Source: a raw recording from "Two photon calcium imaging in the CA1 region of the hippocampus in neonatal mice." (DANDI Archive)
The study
The authors image hippocampal CA1 by two-photon microscopy in awake, head-fixed mouse pups aged 5 to 12 days while recording spontaneous movements, to ask how pyramidal cell and interneuron activity relates to the pup's own movements and whether this changes with age.

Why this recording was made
It is one of many spontaneous-activity sessions; nobody chose it for what it shows, and it may be uneventful. Wild-type (SWISS) pup at postnatal day 8, CA1 pyramidal cell layer. GCaMP6s (AAV1, Syn promoter, injected in the ventricle at P0) is expressed in pyramidal cells and interneurons, with no marker separating them; brightening reports calcium rises. One grey panel, no stimulus. Logged movements: twitches at 11.7, 25.5 and 34.4 s; unclassified movements at 7.9-9.2 and 41.9 s. The clip runs 0 to 59.75 s (216 frames, about 0.28 s apart), each averaging 3 raw frames acquired at about 10.8 Hz, so faster changes are blurred. Nominal 1 µm pixels. The authors motion-corrected it; edges are trimmed, with slight smoothing, fixed contrast and gamma 0.8. Movements can still shift the focal plane; bleaching is uncorrected; the view may be rotated or mirrored.

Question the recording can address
Which cells change brightness, when, and is there any relation to the logged movements?

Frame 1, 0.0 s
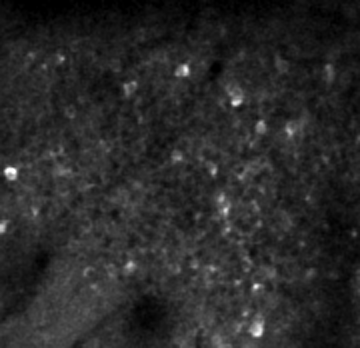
This is the CA1 pyramidal layer of an eight-day-old pup, where densely packed pyramidal cells and scattered interneurons form a network still being wired. When a neuron fires, calcium enters through voltage-gated channels and GCaMP6s brightens, then fades over a second or more, so a brief burst should appear as a quick rise and slow fall. In other recordings from pups this young, limb twitches are often followed by hippocampal early sharp waves (PMC9762703), probably because sensory feedback reaches CA1 through the cortex. GABAergic inhibition is also maturing around this age. The session can therefore show whether cells fire after the logged movements, the first of which begins at 7.9 s, or independently of them.

At this instant, the layer shows no widespread activation. Most somata are faint rings, as expected when the indicator fills a thin shell of cytoplasm around a dark nucleus. About a dozen scattered cells stand out, but one frame cannot tell whether they are firing, recovering from earlier firing or simply express more GCaMP6s. The smooth, soma-poor band at one edge is probably neuropil of an adjoining layer, and the dark gaps are probably vessels or unlabelled tissue. This frame is a starting reference, not a proven resting baseline.

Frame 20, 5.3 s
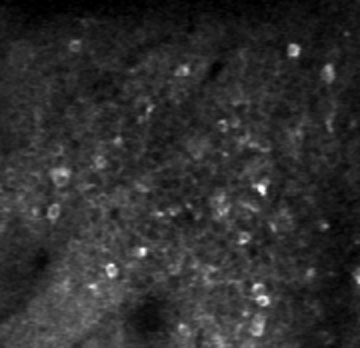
CA1 cells are firing sparsely and in turn, with no logged movement yet, so this activity probably arises within the network or from ongoing input. Between 0.8 and 1.7 s, a neuron at the border of the soma-poor band rises abruptly, and calcium also fills a process running into that band. This suggests a strong burst, probably with spikes invading the dendrite, but does not settle whether it is a pyramidal cell or an interneuron. A close neighbour rises in the same gap, perhaps through shared input or by chance. Both then fade over seconds, as calcium is cleared and GCaMP6s releases it; the neighbour fades sooner.

Several cells bright at 0.0 s fade similarly, so they were already recovering from firing before the recording began. By 5.3 s, a scattered set of other somata has brightened, mostly since 4.4 s, hinting at loosely clustered recruitment before the 7.9 s movement.

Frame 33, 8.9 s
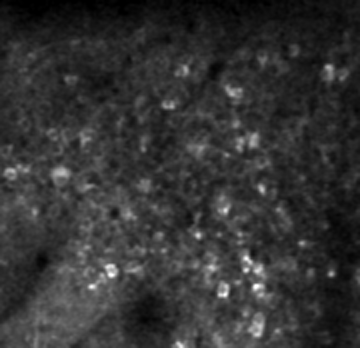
CA1 fires in two surges here, and the larger one comes with the first logged movement. The recruitment that began around 4.4 s first peaks at 6.7 s, as a soma far from the soma-poor band lights by 5.6 s and small groups elsewhere follow by 6.4 to 7 s. It then subsides before the pup moves, so this first surge needs no logged movement.

The strong border neuron of 1.7 s fires again around 7.8 to 8.1 s, so close to the movement's start at 7.9 s that it could lead or follow. Between 8.3 and 8.9 s, roughly 0.4 to 1 s after the pup starts moving, about ten scattered somata brighten, including a tight cluster in the densely labelled part of the layer. Sensory feedback from the moving body could recruit them, though ongoing network input could too, and one coincidence cannot separate the two. The image smears briefly at 8.1 s as the pup moves, but long-bright neurons and dark gaps then regain their place and shape, so a focal shift is unlikely to explain it all.

Several cells active at 5.3 s decay over the interval, consistent with GCaMP6s recovery after brief bursts. Most somata stay dim, so recruitment is sparse rather than network-wide.

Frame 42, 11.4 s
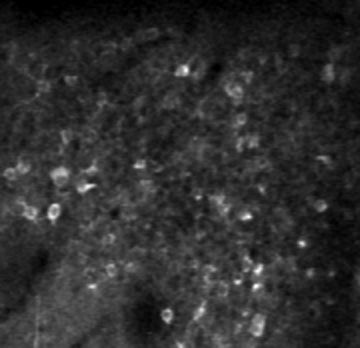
CA1 firing outlasts the movement and passes through successive scattered cells instead of ending in one synchronous burst. Between 8.9 and 9.4 s, around the movement's end at 9.2 s, a neuron bordering the soma-poor band rises abruptly. Calcium fills several branches and a longer process heading into that band, suggesting strong firing, probably with dendritic calcium entry. Its multipolar shape could fit an interneuron, but a pyramidal cell with basal dendrites and an apical trunk remains possible.

This neuron is fading by 10.0 s and dimmer at 10.6 s, when its neighbour has lit up as a bright ring around a dark nucleus. Being adjacent therefore does not make them fire together. Other somata join between 9.7 and 10.6 s, while much of the cluster active at 8.9 s decays.

Delayed feedback or ongoing network drive could sustain this sequence. Faint outlines newly visible at the far edge may partly reflect a small focal shift. The 11.7 s twitch will thus meet an already active layer.

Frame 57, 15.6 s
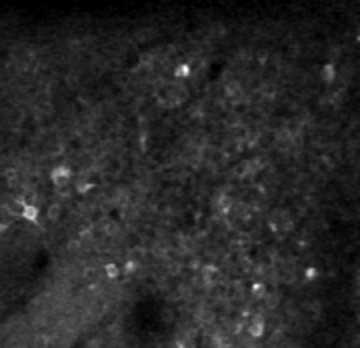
The CA1 layer was already quietening when the 11.7 s twitch arrives, and it keeps quietening afterwards, with no broad recruitment. By 12.2 s, about half a second after the twitch, only a few somata have brightened, including an elongated one in the dense part of the layer and one at the lateral edge. Feedback from the twitch could have driven these few, but so could ongoing activity. A weak answer does not rule out feedback: in anaesthetised rat pups, skin stimulation evokes hippocampal early sharp waves in only about a third of trials (PMC10217913). Most cells active at 11.4 s dim over the next 2 to 4 s, as expected when firing subsides and GCaMP6s recovers. Whether inhibition or weaker excitation ends the episode is unknown.

Isolated firing continues. A compact soma rises around 14 s, and the multipolar border neuron seen at 9.4 s fires again between 14.5 and 15.0 s, with calcium filling its branches. Over 2.5 s after the twitch, this looks more like ongoing drive than direct feedback. Its ring-shaped neighbour keeps fading, again showing separate firing. A few somata stay steadily bright, perhaps from high expression or sustained calcium.

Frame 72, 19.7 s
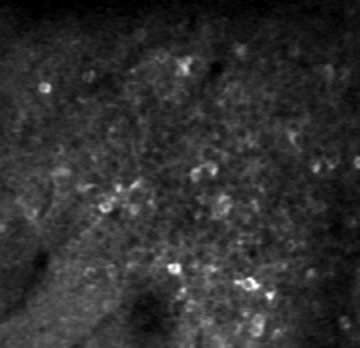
CA1 moves from a lull into a new wave of firing with no logged movement: the last twitch was eight seconds earlier and the next is almost six seconds away. Spontaneous network drive is therefore more likely than sensory feedback, though undetected movement remains possible. This also weakens movement as a necessary trigger for the group at 8.9 s.

Until 16.1 s the layer mostly decays, including the multipolar border neuron. A few somata rise by 17.0 s, and two more by 17.8 s, which then fade. Recruitment builds at 18.9 s beside the soma-poor border, and by 19.7 s a dozen or so cells are bright, including an adjacent pair and several strong rings. This staggered onset suggests that excitation spreads through shared or recurrent inputs, but connections cannot be inferred from timing this coarse. A long-bright soma changes shape at 19.7 s, so a small focal shift may add some apparent recruits; the earlier step-by-step rises still indicate real firing.

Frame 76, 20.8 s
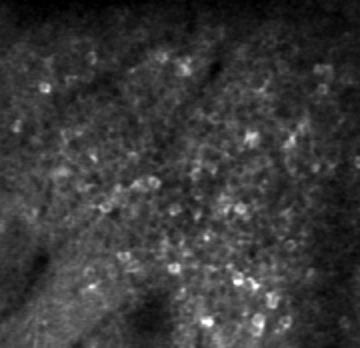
The wave that began without a logged movement accelerates into the steepest recruitment of CA1 so far. In about a second, the sites above a fixed brightness rise go from roughly 30 to over 80. Part of that climb is a shared glow of the tissue between somata, probably neuropil activity as many axons and dendrites carry the wave.

A soma near the lateral edge and a small one in the layer rise by 20.0 s. A compact soma near the large dark gap and another beside an already bright ring jump between 20.3 and 20.6 s, and several rings in the middle of the layer join by 20.8 s. An elongated neuron brightens along its process from 20.3 s, suggesting dendritic calcium entry. Meanwhile, the adjacent pair and several rings prominent at 19.7 s fade, but far more cells join than leave.

Late recruits lie both next to active cells and far from them, so a single front crossing the layer is unlikely. Shared input reaching cells at different delays, perhaps with recurrent excitation, fits better. Some faint rings far from the bright cluster could instead reflect a focal shift, but the abrupt, strong rises are probably firing.

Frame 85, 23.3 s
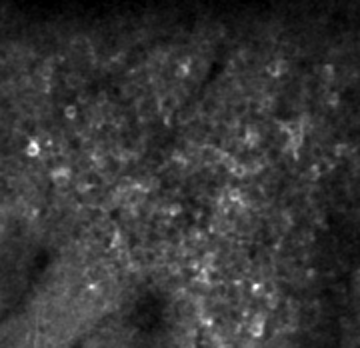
The wave that began without a logged movement reaches its peak in CA1 at about 22 s and then subsides, with firing still passing to new cells. At the peak, more of the layer is active than at any earlier time, and the neuropil between somata glows with it. That is strong evidence that CA1 can reach this level without a logged movement.

The chain of adjacent cells in mid-layer peaks around 21.1 s, then dims. Between 21.1 and 21.7 s, a tight group near the large dark gap rises abruptly, then decays by 23.3 s, suggesting shared input to neighbours, or a single cell with its processes. Another soma, on the opposite side of the layer, brightens by 21.7–22.2 s. After 22.2 s, most active somata and the neuropil dim over one to two seconds, as bursts end and GCaMP6s recovers.

By 23.3 s, two more somata on that side have risen, one strongly, and a branched neuron elsewhere shows calcium in several processes. Several outlines change together at 23.3 s, so a focal shift may contribute, but the strong soma probably fired. The 25.5 s twitch is still two seconds away, so it cannot have triggered these cells through feedback.

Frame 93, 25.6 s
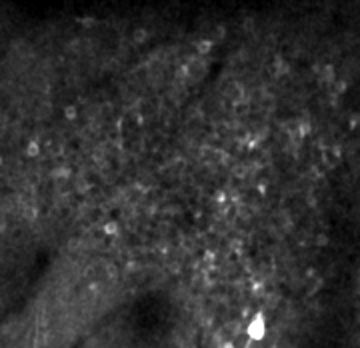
One CA1 neuron fires more strongly than any other seen so far, and it starts clearly before the 25.5 s twitch. A soma already moderately bright at 23.3 s begins to rise at 24.7 s and saturates by 25.0 s, and calcium fills its tapered top and a process leaving its base. The rise leads the twitch by half a second or more, so sensory feedback cannot have triggered it. Ongoing network input, or drive linked to the coming movement, could explain it. Its large, pear-shaped body cannot separate an interneuron from a bursting pyramidal cell.

Elsewhere, the wave keeps dying down to sparse turn-taking. By 24.2 s, a mid-layer soma rises beside a ring that then fades, along with a compact soma nearby and a very bright cell cut by the field edge. A soma on the soma-poor border fires by 25.0 s. The strong cell from 23.3 s decays.

Faint far-edge rings and the branched neuron's change into a compact shape may include a focal shift. At 25.6 s it is too early to judge feedback.

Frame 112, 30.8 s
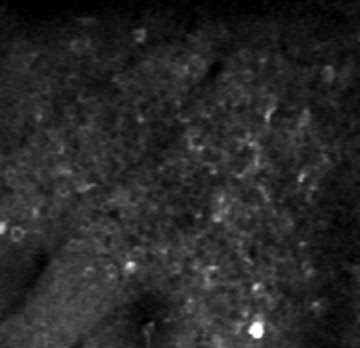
CA1 answers the 25.5 s twitch, or at least follows it, with a broad new volley while the previous wave is still fading. By 26.4 s, within about 0.9 s of the twitch, well over a dozen somata have brightened across the layer, including a row beside the soma-poor border, a lateral group and a far-edge cell with calcium in fine processes. Most rise between 25.6 and 26.4 s, and about twice as many cells start in the 1.4 s after the twitch as in the 1.4 s before. This timing fits sensory feedback. However, the movement-free wave at 22 s involved even more of the layer, and the 11.7 s twitch recruited few cells, so network state probably shapes the response, and coincidence remains possible.

More neurons join by 27.2 s, and an adjacent pair lights by 28.3 s, while a branching chain in mid-layer stays active, either dendrites or touching cell rims. Most cells and the surrounding neuropil then dim through 30.8 s as firing subsides and GCaMP6s recovers. Sparse late firing continues, including a ring at the lateral edge and an elongated cell. The exceptionally strong neuron stays saturated while its processes fade, suggesting slow somatic calcium clearance or continued spiking.

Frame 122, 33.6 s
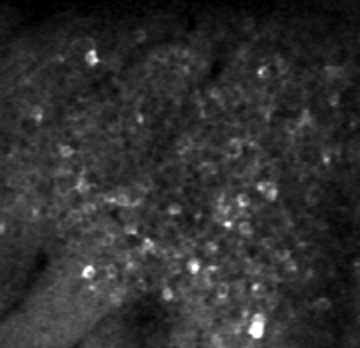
CA1 leaves the lull after the previous episode and starts another wave of firing, about eight seconds after the last logged twitch and before the one at 34.4 s. Feedback from that coming twitch therefore cannot have started it. Ongoing network drive, motor-related input or an undetected movement could.

From 30.8 to 32.2 s, activity mostly decays, apart from one compact soma that fires by 31.4 s and then fades. Recruitment resumes by 32.8 s with a mid-layer pair, two nearby somata and a ring on the soma-poor border, which strengthens through 33.6 s. Another soma begins by 33.1 s and brightens strongly. Many cells then join in a single step at 33.3 s, and by 33.6 s well over a dozen are bright, while the first mid-layer pair already dims, again suggesting shared input with staggered responses.

A neuron at the far edge lights between 33.1 and 33.6 s, with a curved process. Elongated profiles active earlier fade smoothly through this step instead of vanishing, so the jump is mainly firing, though a small focal shift may add faint outlines. The exceptionally strong neuron remains saturated.

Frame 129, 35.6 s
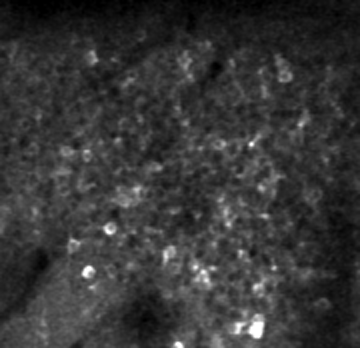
CA1's ongoing wave keeps growing across the 34.4 s twitch, with no clear break that would mark a separate response. Several recruits precede the twitch: a neuron beside the saturated cell strengthens between 33.6 and 34.2 s, and a ring-shaped soma near the soma-poor band appears by 34.2 s, then brightens sharply by 34.5 s. Feedback cannot have started these cells, though it may have boosted the ring.

Between 34.5 and 35.0 s, a soma with a short process lights up and a tight group nearby, already faint at 34.2 s, strengthens. Their timing allows sensory feedback, but fewer cells start in the 1.4 s after the twitch than in the 1.4 s before, and the network was already active. By 35.6 s, a branched border neuron and another at the field edge join. Meanwhile, the mid-layer pair and several compact somata fade. The layer as a whole, including its neuropil, reaches a level at least as high as after the 25.5 s twitch, but most of that climb belongs to a wave that began before this twitch.

The far-edge neuron seen at 33.6 s dims gradually in place, as expected of real firing.

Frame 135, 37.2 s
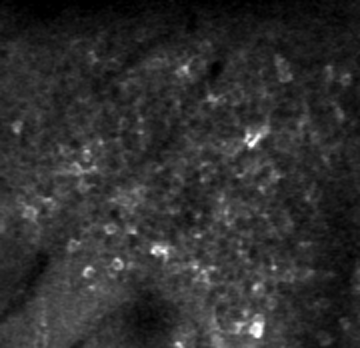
CA1's wave is thinning out, yet activity still passes to single cells and neighbours 1.5 to 2.8 s after the 34.4 s twitch. That is late for direct sensory feedback, so lingering network drive is more likely. An elongated mid-layer profile, just a bright spot at 35.6 s, lights sharply by 35.9 s and stays bright. A second streak joins it at 37.0–37.2 s, either a neighbour firing later or another branch of the same neuron.

Near the large dark gap, a soma rises from 36.1 to 36.4 s against one already fading, while a ring-shaped neuron by the soma-poor band rises in step, suggesting shared input. A thin curved process also appears beside the saturated neuron by 36.4 s. By 36.7 s branched cells light on the opposite side of the layer, among them the multipolar border neuron of 9.4 and 15.0 s, more weakly this time.

Many earlier recruits and the surrounding neuropil dim as GCaMP6s recovers. The saturated neuron's bright area finally shrinks, about 12 s after its jump, so its calcium is probably falling as spiking wanes.

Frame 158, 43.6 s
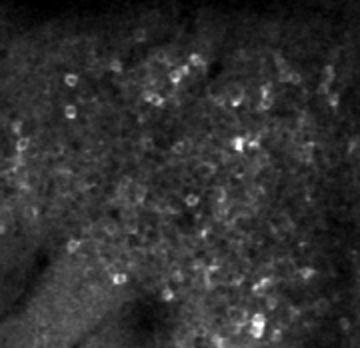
CA1 settles into one of its quietest spells, then fires broadly after the 41.9 s movement. From 37.2 to 41.4 s, most somata and the surrounding neuropil dim as the previous wave's calcium clears, and the elongated mid-layer streaks fade slowly. Isolated firing continues: a compact soma and an edge cell brighten by 38.4 s, and a ring near the soma-poor border by 39.5 s. A thin process lights within that band at the same time, a dendrite or axon whose parent soma cannot be identified.

One neuron on the soma-poor border fires by 41.7 s, at or just before the movement, so it could be led by motor-related or network drive. The image smears at 42.0 s as the pup moves, then sharpens. By 42.5 s only a few cells have joined, including two rings, but well over a dozen are bright by 43.6 s, mostly on the side away from the soma-poor band. Sixteen or so cells start within 1.4 s of the movement against about one in the 1.4 s before. Sensory feedback followed by recurrent recruitment fits this build-up from a quiet layer, but an independent wave remains possible. Altered profiles around the former streak could include a small focal shift.

The exceptionally strong neuron loses its saturation by 38.6 s and shows a dark nucleus again, so its calcium has largely fallen. It then brightens again, more weakly, at 39.7 s and after the movement, which suggests renewed firing.

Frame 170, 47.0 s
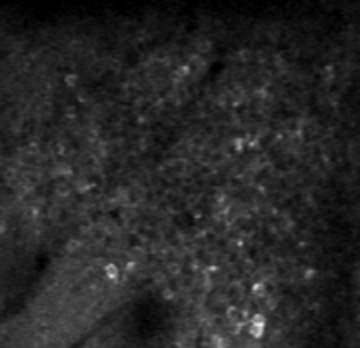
The CA1 wave after the 41.9 s movement peaks around 44.2 s and then dies away. Until 44.7 s it still gains cells: by 44.2 s another soma extends the chain beside the small dark gap and a compact one lights mid-layer, and by 44.7 s a second compact soma and a ring beside the exceptionally strong neuron have risen. Coming 2 to 3 s after the movement, these late recruits more likely reflect network drive than direct feedback.

Most active somata and the surrounding neuropil then dim together through 47.0 s, as expected when firing subsides and GCaMP6s recovers. Their gradual fading in place supports real firing over a focal shift. The exceptionally strong neuron fades with them from its second, smaller rise, so it now behaves like the other cells of the wave and its calcium handling has not failed.

Against this lull, a ring-shaped neuron on the soma-poor border fires between 46.4 and 47.0 s, next to a fading cell, about 5 s after the movement and probably independently of it.

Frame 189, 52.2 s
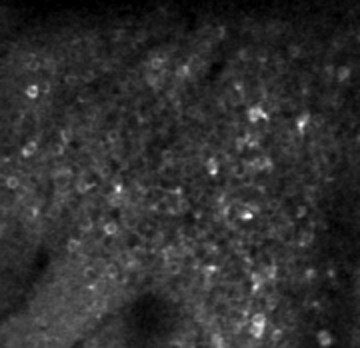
CA1 climbs from its lull into another wave with no logged movement, the last having come about 10 s earlier. As with the waves building near 19 and 33 s, network drive is more likely than feedback, although an unlogged movement could contribute.

The build-up starts with single cells. By 47.8 s a neuron on the soma-poor border fires strongly, then decays over about 3 s. Thin processes light within the band in the same frame and fade by 49.5 s; they are probably dendrites or axons, but cannot be traced to that cell. The ring active at 47.0 s is already fading. Other somata join by 48.6 s, and by 49.5 s a compact mid-layer soma brightens and stays bright, while a branched profile nearby rises and fades.

Recruitment then accelerates: three strong somata appear by 51.4 s, then rings and clusters on both sides of the layer by 52.2 s. A focal shift may add some faint rings, but the earlier staggered rises support real firing.

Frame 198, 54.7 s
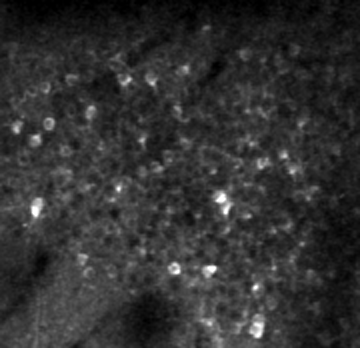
CA1's wave keeps growing without a logged movement, now almost 13 s after the last one, because new cells join faster than the first recruits fade. This prolonged build-up again favours network drive over movement feedback. A compact soma near the large dark gap jumps to saturation between 52.2 and 52.8 s, probably a strong burst, and fades only slowly. A nearby ring-shaped neuron is faint at 53.4 s and bright by 54.5 s, so the two fire more than a second apart.

In mid-layer, a tapered soma rises sharply by 53.4 s. As it fades, a compact profile touching it brightens through 54.7 s, probably a second neuron, though another part of the same cell is possible. The exceptionally strong neuron of 25 s also brightens again by 53.6 s, without saturating broadly, so it still fires and recovers. On the opposite side, two somata light by 53.9 s; a third and a strong elongated cell follow by 54.5 s. Meanwhile, several neurons bright at 52.2 s dim. Such dispersed, staggered recruitment fits shared input with cell-specific delays, perhaps with recurrent excitation, rather than one travelling front.

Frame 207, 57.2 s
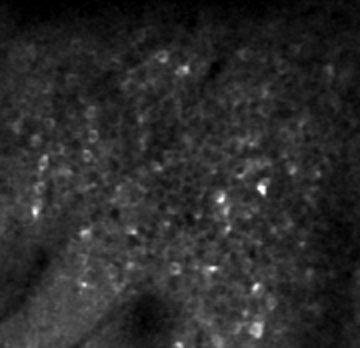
CA1's movement-free wave peaks at about 55.0 s, more than 13 s after the last logged movement, and then winds down as fewer neurons replace those that finish firing. Between 54.7 and 55.0 s, a neuron near the soma-poor border goes from indistinguishable to very bright, with calcium visible in the stubs of its processes, suggesting a strong burst. A row of adjacent mid-layer somata strengthens in the same gap, perhaps through shared input. The border neuron then decays over about 2 s, consistent with calcium clearance and GCaMP6s recovery.

Handover continues: a ring-shaped neuron and another soma appear by 55.6 s. The latter saturates by 56.1 s, when an elongated cell near the lateral edge joins it. By 57.2 s, only a compact mid-layer soma, a small spot near the border and a few faint rings are new, while many earlier recruits and the surrounding neuropil have dimmed. Falling excitation, growing inhibition or recovery after bursting could end the wave; calcium signals alone cannot separate these.

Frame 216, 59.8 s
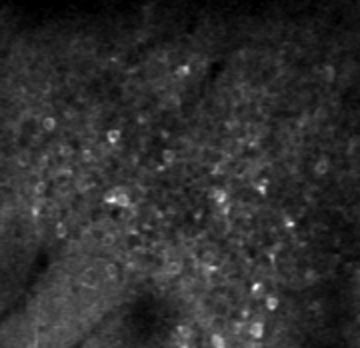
CA1 reaches a partial lull near 58.6 s and then begins another rise, about 17 s after the last logged movement, so continuing network drive remains likelier than feedback. A compact mid-layer soma and a ring-shaped neuron brighten by 57.8 s, then fade over 1 to 2 s as calcium clears and GCaMP6s recovers. New cells then start together: between 58.6 and 59.5 s, the sites above a fixed brightness rise more than double, from about 11 to 27. Two somata on the side away from the soma-poor band rise by 58.9 s, and two strong rings on the opposite side by 59.5 s. The clip ends too soon to show whether this becomes a full wave. A focal shift may add fainter outlines.

Next to a small dark spot in mid-layer, a soma builds gradually from 57.8 to 59.5 s, suggesting repeated spiking. Its neighbour flares only by 59.8 s, so even touching cells fire out of step.

Across the minute, broad firing follows the 25.5 and 41.9 s movements, but the 11.7 s twitch recruits few cells, and three waves start without a logged trigger, including the largest at 22 s. Movement may bias CA1 activity but is apparently not required; five events are too few to test this.

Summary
CA1 at postnatal day 8 works here as a sparse, spontaneously active network. Small sets of neurons fire, GCaMP6s reports their calcium rise, and the signal fades over one to several seconds while other cells take over. A modest rise peaks at 6.7 s. Broader waves then peak near 9, 22, 27, 36, 44 and 55 s, separated by lulls near 16, 32, 41 and 47 s; activity only partly drops between the 22 and 27 s peaks. The largest wave, at 22 s, has no logged movement before it, and the tissue between somata brightens with it. Within each wave, onset times show no clear front crossing the layer, which fits shared input with cell-specific delays, perhaps with recurrent excitation. Most somata stay dim even at the peaks. One neuron saturates by 25.0 s, recovers slowly, and fires again more weakly. A new rise has begun when the clip ends. Calcium alone cannot show whether inhibition, weaker excitation or recovery after bursting ends each episode.

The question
The movie answers this partly. It shows clearly that different scattered cells brighten at different times. The link to movement is unresolved. More cells start in the 1.4 s after a movement than in the 1.4 s before it at 7.9 s (19 against 9), 25.5 s (23 against 10) and 41.9 s (16 against 1). The reverse holds at 11.7 s (3 against 10), where a wave was dying, and at 34.4 s (13 against 20), where one was already running. The waves that begin near 19, 33 and 48 s have no logged trigger, so logged movement is apparently not required. The average rise across all five movements is no larger than about 9% of equally spaced false times would give, so five events cannot establish a relation. Another pup of the same age shows the same mix: firing rises with some movements, yet its largest wave has none logged.

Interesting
1. Broad waves peak 5 to 13 s apart, with or without movement. This could reflect unstable network dynamics that also gate responses to feedback. In mouse CA1 at about day 11, bursts favour 0.1–0.5 Hz and recruit cells almost at random (PMC9762703). Confidence in any regular rhythm is low, with six waves. Longer recordings compared with shuffled event times would test it.

2. One neuron begins to rise at 24.7 s, before the twitch, stays saturated for over 11 s, and is back near its earlier level by 48.6 s, with smaller rises at 39.7, about 42.5 and 53.6 s on the way and after. Prolonged spiking or slow calcium clearance could explain the long plateau; recovery and renewed firing argue against irreversible damage. The time course is fairly certain, its cause is not. Targeted electrical recording with imaging would separate them.

3. A multipolar neuron on the soma-poor border fires at 9.4 and 15.0 s, and more weakly at 36.7 s, with calcium in its branches, out of step with its neighbour. It could be an interneuron or a bursting pyramidal cell. The repeated firing is fairly certain, the identity is not. An interneuron marker such as GAD67-Cre with a red reporter would decide.

